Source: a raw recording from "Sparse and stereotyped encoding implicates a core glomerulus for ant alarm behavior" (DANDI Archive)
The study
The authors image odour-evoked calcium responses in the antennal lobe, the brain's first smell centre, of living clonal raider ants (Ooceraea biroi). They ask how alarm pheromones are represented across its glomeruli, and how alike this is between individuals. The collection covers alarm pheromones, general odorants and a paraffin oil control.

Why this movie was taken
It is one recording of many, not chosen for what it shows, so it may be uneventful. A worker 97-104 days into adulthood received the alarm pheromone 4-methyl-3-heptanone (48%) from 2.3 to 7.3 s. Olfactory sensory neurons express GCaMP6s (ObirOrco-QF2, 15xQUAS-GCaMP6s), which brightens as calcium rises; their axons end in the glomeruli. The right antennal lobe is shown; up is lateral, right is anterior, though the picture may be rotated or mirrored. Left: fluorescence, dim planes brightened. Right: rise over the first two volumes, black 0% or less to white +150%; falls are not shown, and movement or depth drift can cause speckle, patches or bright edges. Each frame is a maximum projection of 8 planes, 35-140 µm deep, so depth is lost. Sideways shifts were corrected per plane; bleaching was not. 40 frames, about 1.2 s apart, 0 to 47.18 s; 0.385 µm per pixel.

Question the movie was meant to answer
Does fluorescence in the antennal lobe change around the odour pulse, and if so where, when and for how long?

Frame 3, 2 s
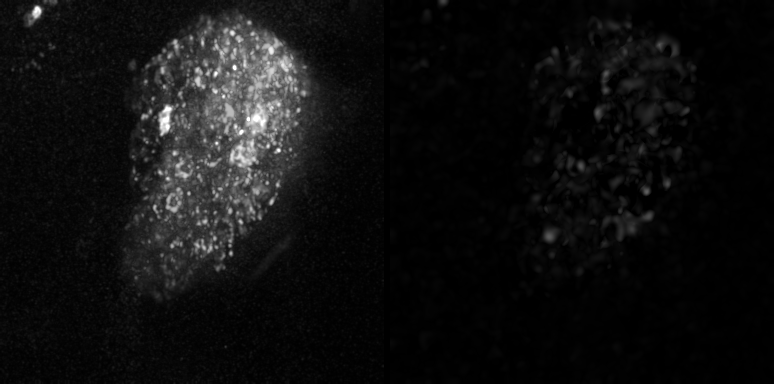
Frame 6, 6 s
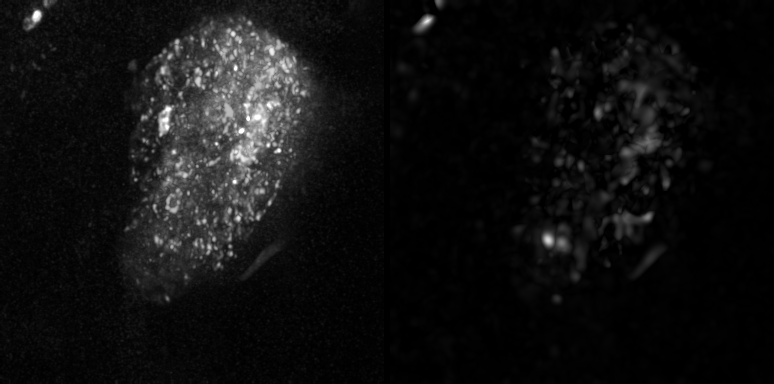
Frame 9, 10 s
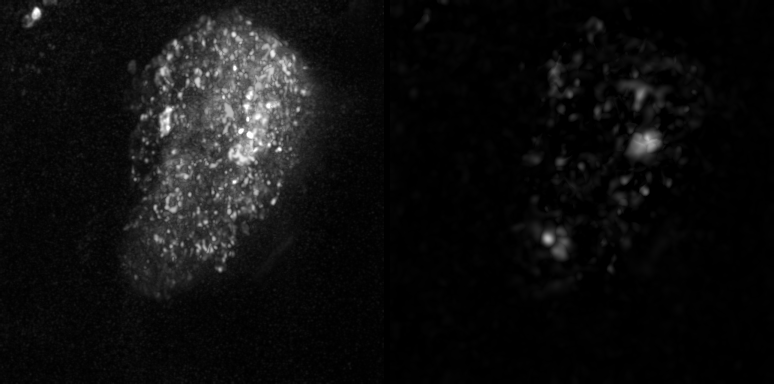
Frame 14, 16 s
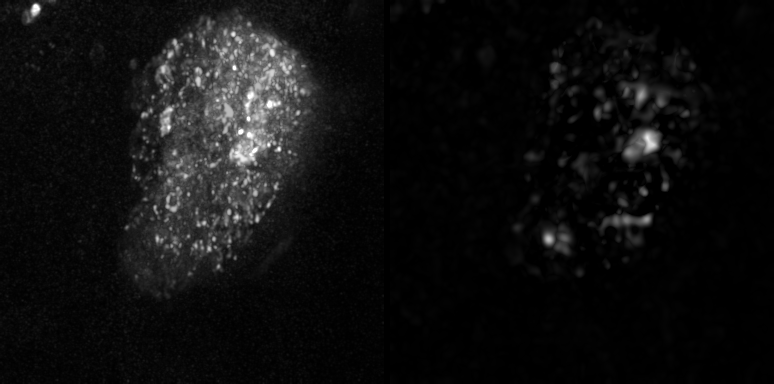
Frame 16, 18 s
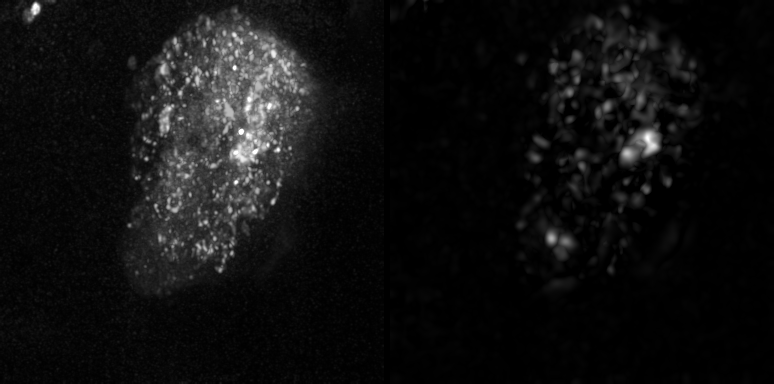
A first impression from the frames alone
An input rises close to odour onset and then stays high for about 40 s. Frames: the spot is near zero in both baseline volumes. It begins to rise in the volume that starts about 0.1 s after valve opening, reaches about 90% in the next, and stays compact at roughly 65-90% to about 45 s apart from dips mostly in displaced volumes. It is still strong at 36-40 s, when the terminals lie much as they did early. Knowledge: GCaMP6s decay alone lasts far less than 38 s, and the anterior site returns to baseline while this one does not. Inference: these could be non-adapting receptor neurons, vapour retained in particular sensilla, prolonged presynaptic calcium, or a spontaneous bout that happened to start near the pulse. With one pulse, and no match found in another recording of this ant, coincidence is a serious rival.

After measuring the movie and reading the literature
A tiny spot brightens once, stays lit
In one recording of an ant's smell centre a dot about 4 micrometres wide roughly doubled in brightness near the time an odour valve opened and stayed brighter for about 40 seconds, but it was seen in one recording only, and slight tissue movement, spontaneous activity and the odour cannot be told apart.

The limits come first. This is one spot, one event, in one of six movies. It was not found in either of two other recordings of the same ant, one of which is poorly aligned. No paraffin oil trial, full depth stack or calcium-insensitive label was available, so the cause is untested.

What is seen: in the presumed posteromedial lobe a compact spot rises from 2% to 36% and then 92% dF/F over frames 2-4, averages 75% to frame 38 and declines only slowly. The left fluorescence panel shows it too. It is the largest persistent up-step among 146 bright puncta. The anterior odour site meanwhile returns almost to baseline. GCaMP6s decay alone would not give such a plateau.

What must be corrected: the spot is 4.1 um wide, where odour-responsive sites measure 8-10 um. It is terminal-sized, not glomerulus-sized. Its dips are deep, and in a displaced volume its peak pixel falls to 51 grey levels, almost its baseline of 46-49.

The timing is less telling than it looks. The baseline is the first two volumes, so any lasting departure from it first appears at frame 3, the valve volume. Across the six movies 30 of 62 rising sites cross quarter-maximum there, including 13 of 15 at a low dose. Puncta steps above 1.5x at that change-point occur in 5 of 6 movies. The main compact odour sites of three ants start at frame 6, and the group's later paper averages frames 1-5 as baseline.

Is it calcium? Tissue structure around the spot predicts a bright spot in the baseline frames, where it was dim, and frame pairs with similar surroundings never differ as much as baseline and frame 4. But the regression explains little, and a related control flags 7 of 145 other puncta while missing this one at its peak pixel. With 8 of 33 planes projected to one image, a small bright terminal moving into a sampled plane could have produced the whole effect.

My judgement (inference): local displacement or start-of-recording settling about 45%; spontaneous calcium plateau about 32%; sustained odour response about 15%; airflow about 8%. Calcium of some kind is thus slightly more likely than not, but no single biological cause leads. The nearest opened paper, PMC5960692, already shows prolonged receptor-axon calcium in flies; only a sub-glomerular plateau in an ant would be new, and it is unproven. The source paper could not be read. The full stack and all this ant's trials would decide it.

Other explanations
1. Spontaneous or coincidental calcium plateau in a small terminal cluster, about 32%. For: outlier size among puncta; persistence; no same-ant repeat (0 of 2). Against: one event; no independent sign of calcium; step coincides with the end of the baseline window, where artefact steps are common.
2. Odour-evoked sustained activity or retained vapour, about 15%. For: rises in the volume starting about 0.1 s after stated valve opening; prolonged receptor-axon calcium exists in flies. Against: the main compact odour sites in the three 4-methyl-3-heptanone movies of three ants with clear onsets (this one, rec_16003683, rec_15996423) cross quarter-maximum at frame 6, 3 of 3, though in rec_16003683 a weaker site starts at frame 4 and the displaced rec_16005102 gives frames 4-6; smaller than a glomerulus; no repeat. Retained vapour should also hold up the anterior site, which decays.
3. Airflow or valve-evoked signal, about 8%. For: earlier than the main odour sites. Against: no repeat; 40 s persistence is unexpected.
4. GCaMP6s decay alone: does not explain a plateau (established kinetics, seconds; tau here about 135 s).
5. Bleaching or saturation: bleaching has the wrong sign; disc mean at most 119 of 255.

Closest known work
Nearest opened: PMC5960692 (passages): fly receptor-neuron axons with prolonged calcium outlasting a 10-s odour. Same: receptor axons staying high. Differs: whole glomeruli, repeated, odour-specific. Left as new: only a possible sub-glomerular plateau of about 40 s in an adult ant, unproven.
PMC11265976 (opened, passages): same species, indicator and odours; whole-glomerulus alarm responses. No isolated small spot or 40-s plateau in the passages read.
PMC13733831 (opened; abstract only available): spontaneous receptor-neuron calcium events in clonal raider ant pupae. Differs: pupae; no adult plateau in the abstract.
PMC9028461 (not opened): review of time-dependent odour sensitivity, a lead only.

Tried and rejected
Global sideways drift: residual shifts at most 0.4 px. Global depth drift alone: disfavoured by surround regression and pair comparison, but my first report overstated these; a control flagged 7 of 145 other puncta. My earlier 4-18% estimate for chance timing is withdrawn, because steps cluster at the end of the baseline window. A step of 1.72x down at (241,242), frame 26, was checked and is intermittent flicker, not a lasting step; it shows the detector also picks up flicker. Step detector positive control: many steps in displaced rec_16005102 (28 up, 45 down at frame 4), and the known anterior odour site. Bar as depth proxy: no step at frames 3-4, but too dim to rely on. Absolute step counts ended in an error and were replaced. Spot's plane and scan time within a volume: not recoverable.

